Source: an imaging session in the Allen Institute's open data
# A different cast for every stimulus at the top of mouse visual cortex

Watch the uppermost excitatory neurons of this mouse's visual cortex for five minutes, and a small minority seem to do most of the work. Change the kind of stimulus and that minority falls quiet, while another takes over. Cells that fire vigorously to flashed photographs almost ignore a natural film. When the programme ends, a further group, quiet for nearly an hour, becomes active.

This mouse also ran in 130 short sprints, scattered across every kind of stimulus. The sprints left the choice of cells largely alone and changed how strongly they fired. Running more than doubled activity during flashed spots and pictures, yet added only about a third during the film.

## The tissue and the experiment

Primary visual cortex receives signals from the eye through the thalamus. They arrive mainly in layer 4 and pass up to layers 2 and 3, whose pyramidal cells project to other cortical areas. Above these lies layer 1, a mesh of dendrites and axons carrying feedback and signals about the animal's state. Cells near this border are known to be hard to drive: the share responding to gratings nearly doubles between upper layer 2 and layer 4 (O'Herron and colleagues, 2020).

This Allen Institute V1 Deep Dive session covers that border in one male mouse, 103 days old. Its excitatory neurons made the calcium indicator GCaMP6s. Six planes, 50 to 130 micrometres deep, were imaged six times a second for an hour. Counting cells seen in several planes only once leaves 627 neurons, 90% of them at 98 micrometres or deeper. "Activity" here means a cell's calcium transients, apart from the glow of the surrounding fibres. It is an indirect measure that favours bursts of spikes.

The mouse had no task, and each kind of stimulus came in its own blocks of several minutes. It saw drifting gratings, either filling the screen or confined to a patch, for two seconds with one-second gaps. It also saw scattered light and dark spots, and natural pictures, both changing about three times a second. The rest was a 30-second film shown 30 times and five minutes of grey. It ran 26% of the time, typically for 7 seconds at about 37 cm/s, with 11-second pauses.

Full-screen gratings drew selective responses from 29% of cells and patches from 24%. Spots revealed a receptive field, the region of space a cell responds to, in 19%. Pictures drew repeatable responses from 44% and the film from 56%. In all, 91% responded to something, although wholly silent cells probably went undetected.

## 1. Each kind of stimulus recruits its own cells

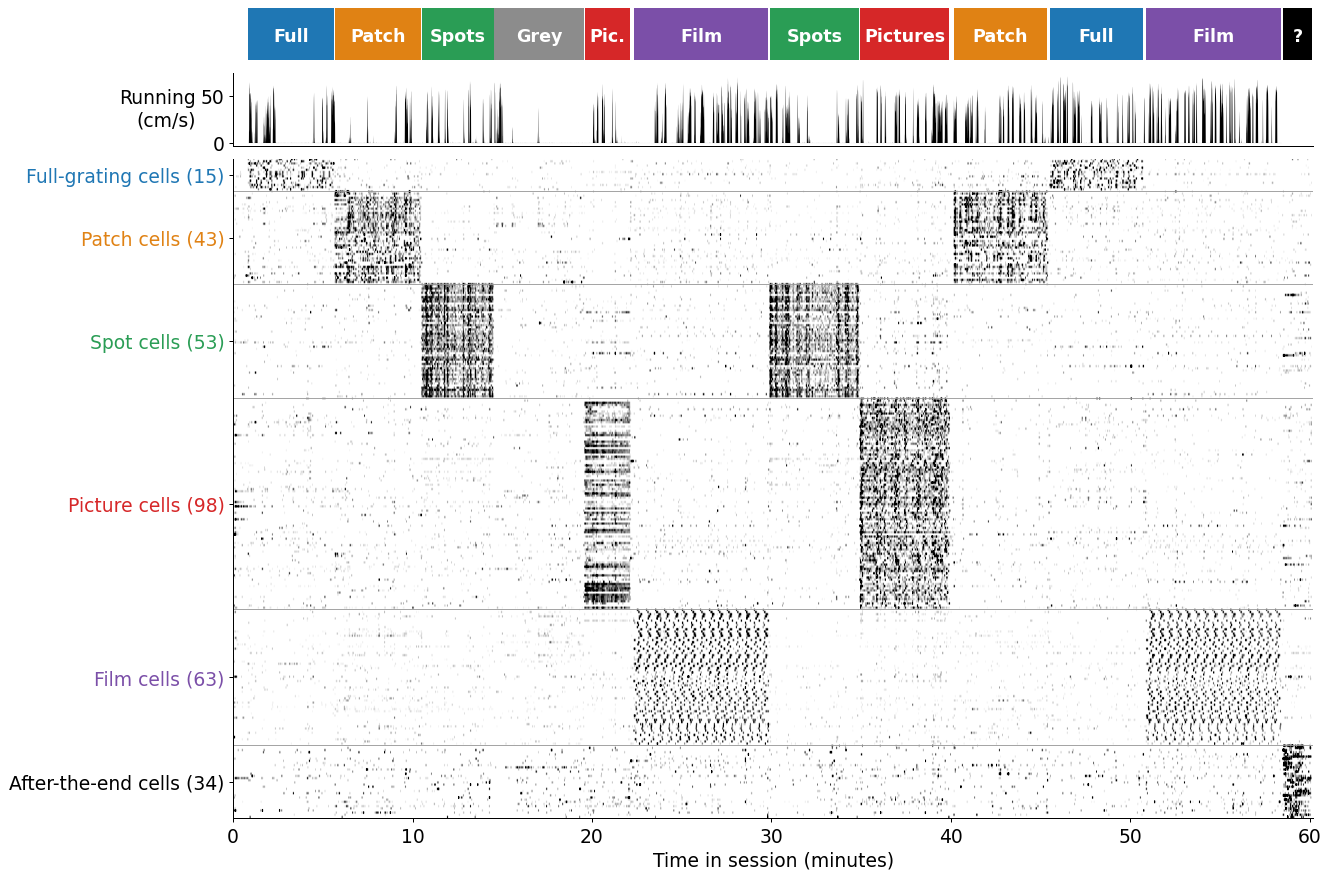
Each row above is a neuron, dark where it was active. In the first showing of each stimulus, 272 cells were strongly active for one kind and at least three times more active for it than for any other. They formed five casts: 15 full-grating cells, 43 patch cells, 53 spot cells, 98 picture cells and 63 film cells.

The later showings (for pictures, the second half of the same block) test this sorting independently. Of the 272 cells, 266 kept their preference. The typical cell was about 13 times more active for its own stimulus than for its second best, or five to seven times if the faintest signals are counted too. Four of the casts each supplied 53 to 68% of all activity during their stimulus. The small full-grating cast supplied 25%.

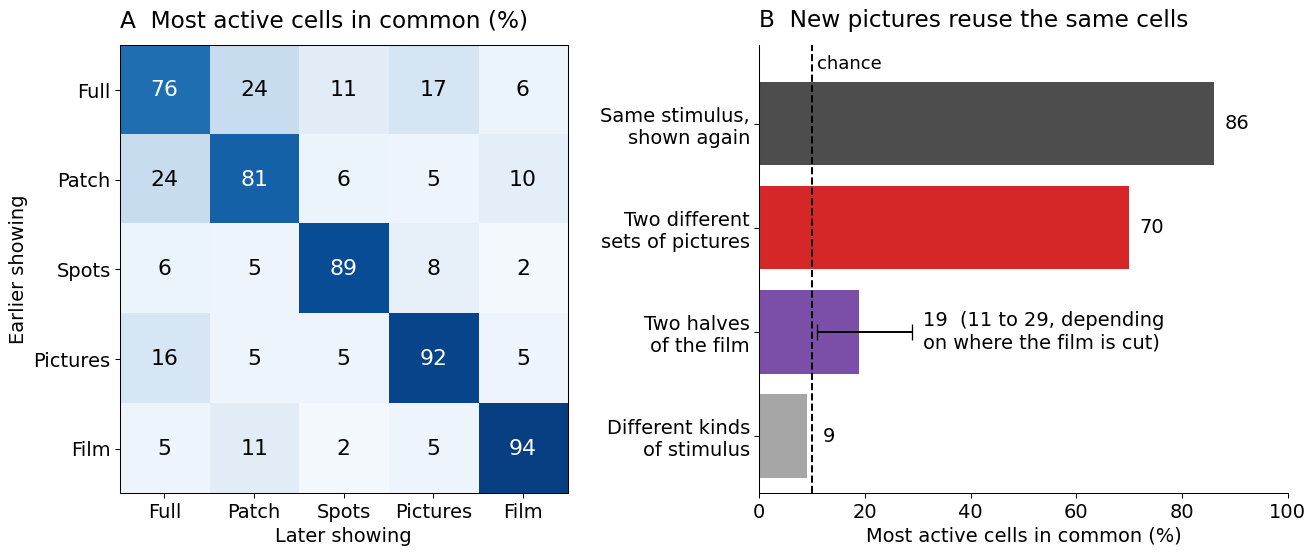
The most active tenth of the population tells the same story (panel A). When a stimulus returned, on average 86% of these cells were the same. Between different kinds of stimulus, 9% were the same, where chance gives 10%. Drift of the tissue cannot explain this, because casts came back after gaps of up to 40 minutes. Nor can running: 74% of the leading cells were shared even between an early showing at rest and a later one on the run.

The casts are thus close to independent draws from the population, with two exceptions. The two grating sizes shared 24% of their leading cells, and spots and film only 2%. Among strongly active cells, 71% had a single dominant stimulus, and independent preferences would already give 65%. The casts were also intermingled, with no difference in depth and no tendency for neighbours to belong together.

The probable mechanism is a high firing threshold under strong inhibition, so that only an unusually good match to a cell's inputs produces a burst. A cell that looks unresponsive at this depth has often just not met its stimulus.

## 2. Flashed pictures draw on a pool of cells that the film barely reaches

Pictures and film are both natural scenes, yet picture cells kept only 2% of their activity during the film. One explanation is that each cell needs a rare feature, which the film happened to lack. That kind of account fits the film cells. Each was strongly active for a median of 1.75 seconds in the 30, and two halves of the film shared only about a fifth of their leading cells (panel B). The film cast is a relay of cells, each tied to its own moment.

Picture cells were nearly as choosy, with a median of 7 of the 118 pictures supplying half of a cell's activity. But different pictures kept drawing on the same pool. Two sets of 44 with none in common, each lasting about as long as half the film, shared 70% of their leading cells. Half a film probably holds far fewer distinct scenes, yet even two sets of five pictures shared 50 to 60%. A loop of just 12 drew about as much activity from the pool as the full set, though mostly from half of its cells.

My guess is that these cells need detailed structure to appear suddenly, and adapt to the gradual changes of a film. Suddenness alone is insufficient, since the onset of a full-screen grating raised them to only 4% of their picture level. The pictures and film were not available for inspection, so differences in contrast or content remain possible causes.

Nearly all spot cells, 51 of 53, had a receptive field that spots could map, as expected of cells chosen for answering spots. Only 14 of the 219 cells in the other casts did. About three quarters of spot cells responded mainly to either light or dark. Yet gratings and film covered the same locations and drew only 2% of their spot activity. Contrast around the receptive field probably suppresses them. The cells easiest to map with spots thus contributed very little during the film.

## 3. A larger grating evokes less activity, in different cells

A grating patch evoked twice as much total activity as a full-screen grating. In the resting mouse, the full-screen grating lifted the population only about 15% above its grey-screen level. The typical patch-tuned cell kept a tenth of its best response when the grating filled the screen.

This is surround suppression, which other work attributes partly to somatostatin interneurons that pool activity over a wide area. It was far from universal, however. Of 251 grating-tuned cells, 110 responded at least twice as strongly to the patch, and 112 at least twice as strongly to the full screen. Some of the latter may have receptive fields at or beyond the edge of the patch. The 82 cells tuned to both kept their preferred orientation, with a median difference of 10 degrees. Size largely decided whether a cell fired, while its orientation preference stayed put.

## 4. Running amplifies some stimuli far more than others

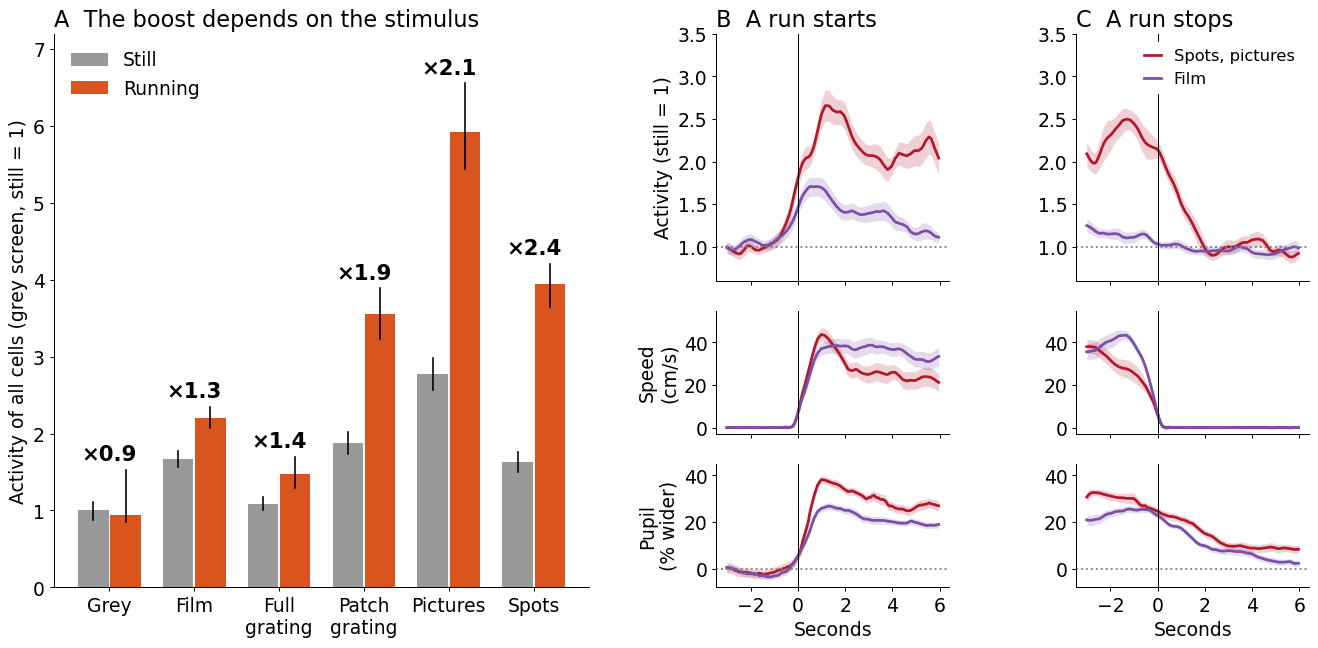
Running multiplied population activity by 2.4 during spots, 2.1 during the 118 pictures and 1.9 during grating patches. The factor was only 1.4 for full-screen gratings and 1.3 for the film (panel A). Each was uncertain by about 0.1 to 0.2. Among cells active for each stimulus, running reliably boosted 84% during spots and 14% during the film. On grey it had no detectable effect, although the mouse ran for only 21 seconds there.

The pattern repeated across the hour. The two spot blocks gave 2.4 and 2.5, and both film blocks gave 1.3. Average running speeds were similar, at 32 to 38 cm/s. The differences survived comparing identical pictures or film moments, and matching eye position. The fibres of layer 1 showed them too, brightening by 10% with running during pictures and by 3% during the film.

The difference does not arise only because each stimulus has its own cells. In 34 cells that responded to both, running multiplied picture activity by a median of 3.9 and film activity by 1.4, and 27 cells showed the larger boost for pictures. Response size explains part of this, because weak responses grew proportionally more. For middling responses of equal size, the factors were 1.8 and 1.4. Two results are less tidy. The 12-picture loop gave only 1.6, and in 33 cells driven by both grating sizes the advantage for patches was not reliable.

The boost carried information. A single population response identified one picture out of 60 on about 30% of resting trials and 55 to 70% of running trials. For moments of the film, accuracy barely moved, from 39% to 42%. Other ways of reading the activity changed these figures considerably, but always favoured running for pictures.

Running is known to affect excitatory cells much more during visual stimulation than in darkness (Pakan and colleagues, 2016). In deeper layers it weakens surround suppression (Ayaz and colleagues, 2013). That predicts a larger boost for full-screen gratings, the opposite of what this population did. A better fit comes from Dipoppa and colleagues (2018). They found that running strengthens somatostatin cells' responses to large stimuli, and the responses of VIP interneurons, which inhibit somatostatin cells, to small ones. Large, continuous stimuli may therefore recruit extra inhibition that cancels much of the boost. Flashed pictures, though large, might outpace it. This is a guess, as no interneurons were recorded.

## 5. The boost tracks the run more closely than the pupil

During spots and pictures, activity rose as the wheel began to turn and stayed high through the run (panel B). It was back at its resting level about two seconds after the mouse stopped (panel C), and part of that delay is the slowness of the calcium signal. Two to four seconds after the stop, the pupil was still 11% wider than at rest. The film's boost was briefer, peaking near 1.7 and sinking to about 1.2 within five seconds while the mouse ran on.

Speed mattered little. During spots, slow running gave a factor of 2.4 and running above 45 cm/s gave 2.5. In the resting mouse, activity with a wide pupil was 0.85 to 1.09 times that with a narrow one, depending on the stimulus. At equal pupil size, running still multiplied activity by 1.6 to 2 for spots, pictures and patches and by 1.2 for the film, while the boost for full-screen gratings vanished. For most stimuli that comparison rests on under a minute of data.

The eyes moved with the body, making about 8 gaze shifts per minute during running and 0.7 at rest. During the film, activity rose by 18% just after a shift. Shifts clustered at the starts and ends of runs, however, and those in mid-run had no reliable effect. Leaving them out preserved the running boost.

For flashed stimuli, the circuit thus behaves as though it had a switch that is on for the length of a run. Acetylcholine released during movement is a plausible cause, as is a movement signal arriving through the thalamus. The session cannot separate these from a fast form of arousal that pupil size reports poorly.

## 6. Responses fade over tens of seconds

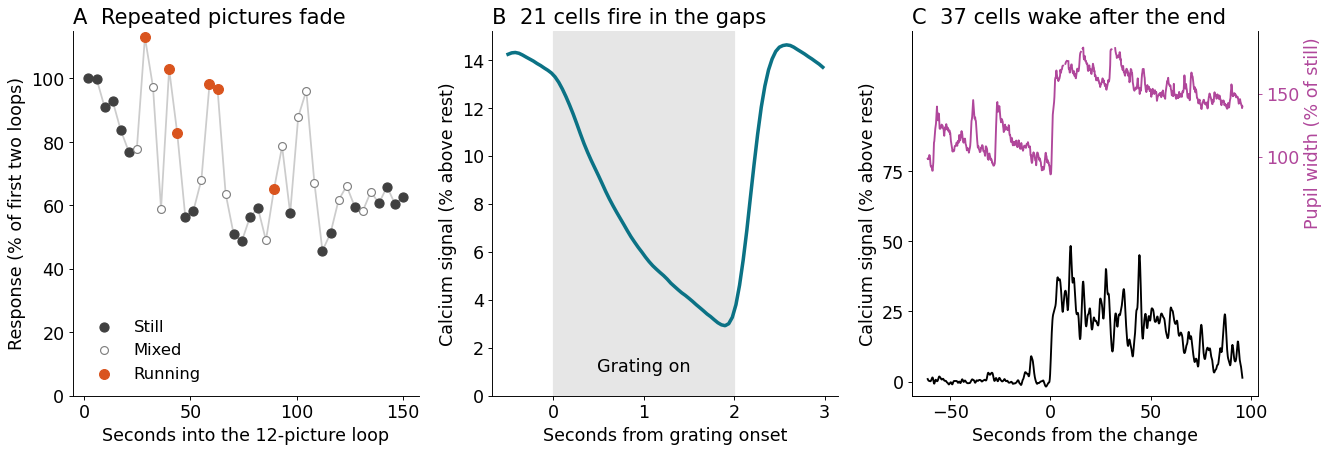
When 12 pictures cycled every 3.8 seconds, straight after the long grey screen, the 90 most active cells lost about a quarter of their response within six loops, while the mouse sat still (panel A). After about 45 seconds their resting response had settled at 57% of its starting value, and 80% of the cells had declined. Sprints lifted the response to 93% on average. They did not reset it, since it was back at 53% just afterwards. Running seems to multiply whatever response remains.

Fading did not require a repeating sequence. Resting responses to the ever-changing spots were 1.5 to 1.7 times higher in a block's first half-minute than later. Across ten stimulus blocks, the first second and a half held a median of 1.8 times the block's later activity, although the two largest bursts coincided with running.

A single preceding grating had no measurable effect that depended on its orientation. Responses after a grating of the same orientation were 1.0 times those after a very different one, for both sizes, with an uncertainty of 15 to 20%.

Slowly accumulating synaptic depression or inhibition could produce the fade. So could waning alertness after a change of stimulus, which cannot be excluded because the pupil was not measurable at the start of the picture loop.

## 7. A few cells fire when the grating goes away

Twenty-one cells, 3% of the population, fired in the gaps between gratings. In the later grating blocks, which played no part in identifying them, they were six times more active in the gap than during the grating, and 15 showed the effect individually. Their average calcium signal, dominated by two very active cells, rose halfway within about 0.2 seconds of the grating's end (panel B). Only one cared which orientation had just vanished.

The group mixed two behaviours. About half were more active on the long grey screen than in the gaps: gratings suppressed them, and one second was too short for full recovery. Most of the others fired little on steady grey and burst to about eight times that level when a grating ended. Together the gap cells supplied 24% of all activity on grey, three quarters of it from just four cells. A handful of neurons therefore produced a sizeable share of the apparently spontaneous activity.

The first kind probably receive steady excitation, held down by inhibition that pools all orientations. The second may rebound from inhibition, or be excited by the disappearance itself. A few gap cells were also active during the film, so not every kind of contrast suppresses them.

## 8. Another cast appears after the programme ends

About eight seconds after the last film, the pupil abruptly widened. It averaged 66% wider than just before for the remaining minute and a half, well beyond its usual size during running. The screen most likely went dark, although neither the display nor running was logged by then.

From that moment 37 cells, 6% of the population, became strongly active (panel C). Thirty-four belonged to none of the five casts, and none was a gap cell. They were identified from the first half of this period. In the second half their activity was waning but still about ten times that in any stimulus block, and 29 individually exceeded their own best block. Comparable stretches earlier in the session typically yielded 3 such cells, and never more than 17.

These cells had stayed quiet through the sprints and earlier moments of very wide pupil, so ordinary arousal is an unlikely cause, though a startle remains possible. They may receive sustained input from retinal pathways that signal dimming, or be released from inhibition that a lit screen maintains. Most were quiet in the first seconds of the recording, when the screen may also have been dark, so they might signal a recent fall in light. This was a single event, and it is the least secure finding here.

## What this suggests about upper layer 2

In this mouse, the stimulus determined which small group of cells was active, and running scaled their activity by a factor that itself depended on the stimulus. Areas receiving this output would get spots, flashed scenes and this one film through largely different neurons, with the first two favoured during a sprint. Whether these casts are lasting cell types with their own connections, or the most strongly driven members of one continuous population, cannot be decided from one hour in one animal.

